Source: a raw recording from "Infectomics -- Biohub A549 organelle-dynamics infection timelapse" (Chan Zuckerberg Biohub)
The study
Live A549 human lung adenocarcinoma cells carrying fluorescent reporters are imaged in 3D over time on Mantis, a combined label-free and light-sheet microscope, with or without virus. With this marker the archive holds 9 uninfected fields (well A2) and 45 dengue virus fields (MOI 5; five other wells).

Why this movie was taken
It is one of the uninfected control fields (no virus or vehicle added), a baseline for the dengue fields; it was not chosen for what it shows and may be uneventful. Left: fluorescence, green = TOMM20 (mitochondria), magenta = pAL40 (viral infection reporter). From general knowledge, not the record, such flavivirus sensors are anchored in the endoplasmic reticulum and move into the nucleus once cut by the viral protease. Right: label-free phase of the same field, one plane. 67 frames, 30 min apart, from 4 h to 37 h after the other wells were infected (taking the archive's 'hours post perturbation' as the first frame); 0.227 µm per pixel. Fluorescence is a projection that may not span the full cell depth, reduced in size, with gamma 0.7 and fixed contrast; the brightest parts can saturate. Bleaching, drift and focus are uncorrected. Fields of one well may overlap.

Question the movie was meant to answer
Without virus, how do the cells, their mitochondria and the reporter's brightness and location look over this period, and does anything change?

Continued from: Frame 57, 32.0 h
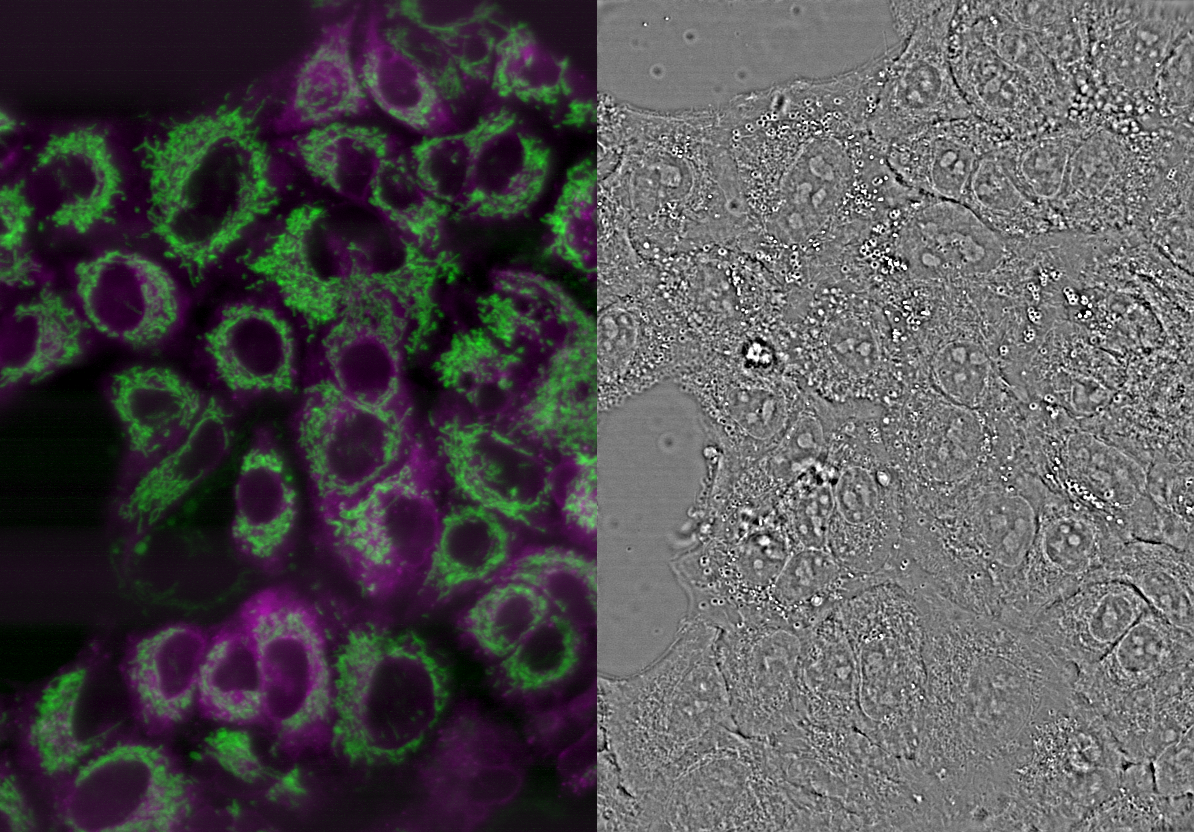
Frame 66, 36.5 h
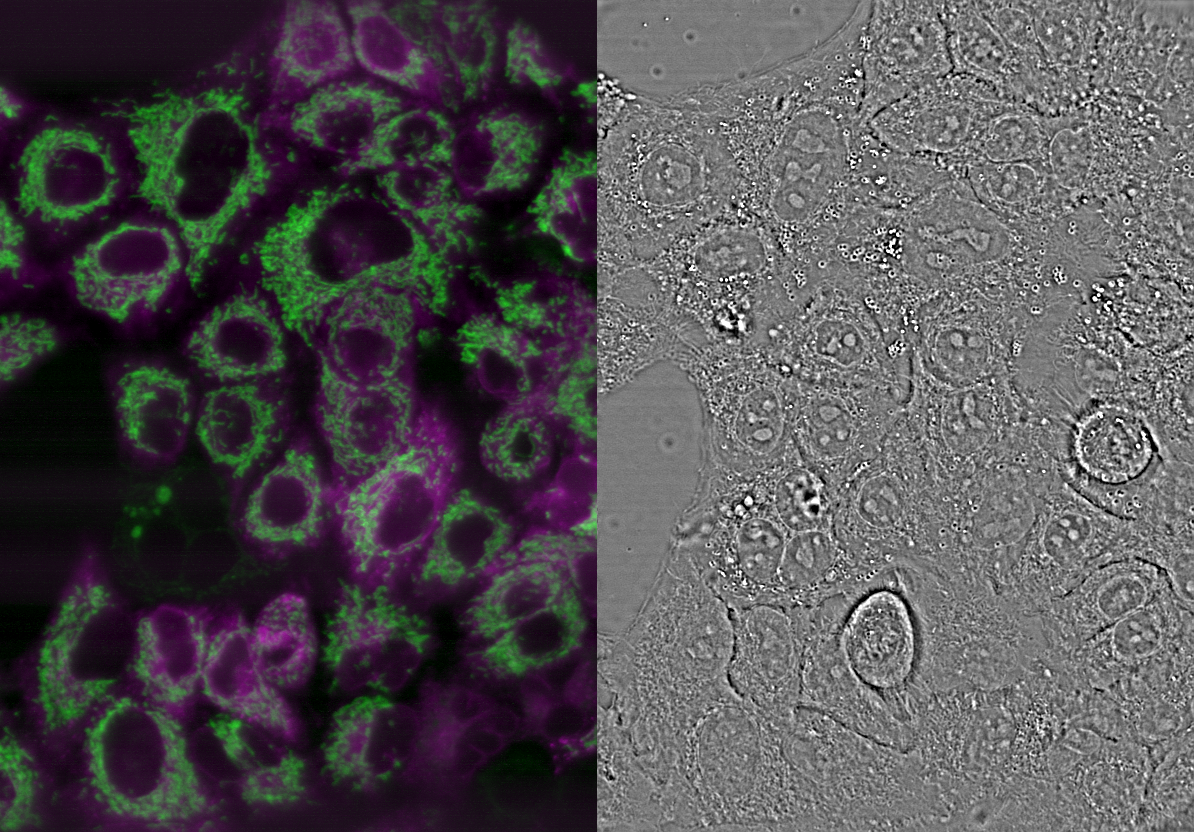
The sheet resumes dividing late, which makes the quiet stretch another pause rather than arrest. The large flat cell beside the bright reporter cluster still has a mitochondria-ringed nucleus at 34.0 h. By 35.0 h it is a constricted pair, and by 35.5 h two respreading daughters ringed by mitochondria, the eighteenth division seen.

Three more cells round up. One at the lower right corner is a sphere at 35.5 h, with a bar that is probably metaphase chromosomes, and is no longer round at 36.0 h; its cleavage is out of view. It is TOMM20-dim like the cell that divided there at 17 h, so it may descend from it. One near the right border is rounded by 36.0 h and keeps its mitochondria around a dark core at 36.5 h, probably the condensed chromosomes. A strong reporter expresser rounds only in the last half hour, with mitochondria and pAL40 crowding its former nuclear area. Mitotic envelope breakdown would explain that mixing without viral cleavage.

The spindle-shaped edge cell rounds back up with a mitochondrial ring, so its stretch was transient. The cell above the centre rejoins its flanking masses into a cup. Refractile clusters and TOMM20 spots persist near the dim progeny, so clearance remains incomplete. No interphase nucleus clearly gains pAL40.

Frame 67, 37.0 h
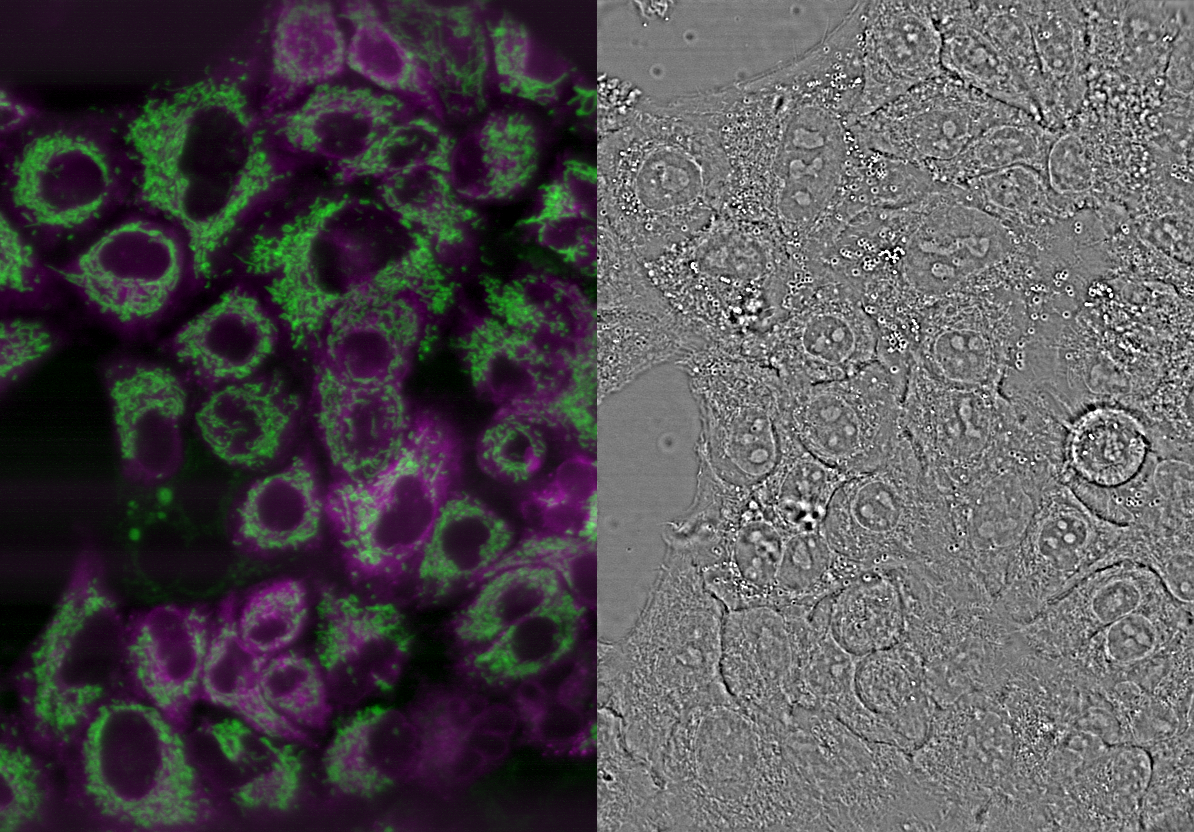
The strong reporter expresser completes the nineteenth division seen, so the uninfected sheet is still cycling when the movie ends. The single rounded cell of 36.5 h is now two low daughters, and mitochondria already ring both nuclear areas. pAL40 again lies mainly around darker nuclei, which supports mitotic mixing rather than cleavage as the cause of its earlier spread.

The rounded cell near the right border has not cleaved an hour after it was first seen rounded, about one frame longer than the slower divisions here. Its mitochondria still surround a dark core, with a pAL40 patch to one side. It may be held before anaphase, but at half-hour sampling the excess could be small; its outcome is unknown.

A cell by the left gap elongates as its mitochondria cap one end of its nucleus, again probably repositioning. In the central bright expresser, some threads become rounded, ring-like mitochondria, possibly local stress or remodelling, but one frame cannot show whether this lasts. No interphase nucleus clearly gains pAL40: nuclei still carry roughly half the reporter signal of their surrounding cytoplasm, so its location stays at baseline to 37 h.

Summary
Uninfected A549 cells work here as a proliferating, motile epithelial sheet. I followed about nineteen divisions between 4 and 37 h, plus three probable ones at the margins of view (about 14, 30.5 and 35.5 h). Most cells rounded and cleaved within about an hour, with mitochondria dispersed or compacted as the nuclear area disappeared. Mitochondria then ringed the daughter nuclei within about half an hour, and the daughters flattened back into the sheet. Divisions came in bursts with quieter stretches (about 10–13 h and 28–34 h). Cells advancing over free substrate, probably by lamellipodia, closed the enclosed gap by 12.5 h and reduced the left one to about a quarter of its visible area by 37 h, so the layer became more crowded.

Interphase cells kept mostly threadlike TOMM20 networks while shifting them between rings, crescents and cups, probably through nuclear movement and microtubule transport. One division, at 4.5–5 h, looked multipolar; at 24 h one of its progeny blebbed and its mitochondria broke into granules, so it probably died. At 37 h one rounded cell remained uncleaved.

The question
The movie answers most of this. Without virus, cells divide, migrate and crowd together, and mitochondria stay largely threadlike, apart from the dead cell's granules and spots from 24.0 h and some ring-like mitochondria at 37.0 h. pAL40 location is stable: nuclei carry about 0.5–0.6 of the reporter signal of the surrounding cytoplasm throughout, as in two other uninfected fields, whereas in one dengue field the same ratio rises from about 0.5 at 4–9 h to above 5 by 15–20 h. Haze over strong expressers' nuclei is already present at 4.0 h. Brightness does change: the brightest 1% of reporter signal falls to about a third and of TOMM20 to under half, with the first values partly clipped. The two other uninfected fields also fade, so bleaching or falling expression is likelier than anything peculiar to these cells. All these controls come from one well and may overlap, so they cannot set the normal range.

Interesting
1. The apparently multipolar division left about four nuclei, three after 24 h. The progeny may carry unbalanced genomes, one of them lethal; reduced viability after multipolar division is known (PMC6422193). I am fairly confident of the multipolar split and of the death, less so of the link between them. That one died alone suggests it was a separate cell. Tracking with a DNA label, a membrane marker and a caspase sensor would test this.

2. Two large cells with big, multi-nucleolar nuclei were not seen to divide, while their mitochondria repeatedly switched between ring, crescent and split or cup forms. They may be polyploid or senescent. The switching is clear; their state is a guess. DNA content, EdU and senescence staining would test it, and nocodazole or dynein and kinesin inhibition would test transport.

3. Strong expressers show nuclear pAL40 haze without virus, and mitosis briefly mixes the reporter through the cell. Either could mimic infection in single frames if absolute nuclear brightness is used; the nucleus-to-cytoplasm ratio separates them, at least from the one dengue field. I am confident of the haze, not its cause. Optical sections, a nuclear marker and a non-cleavable sensor would separate overlying cytoplasm from nuclear reporter.

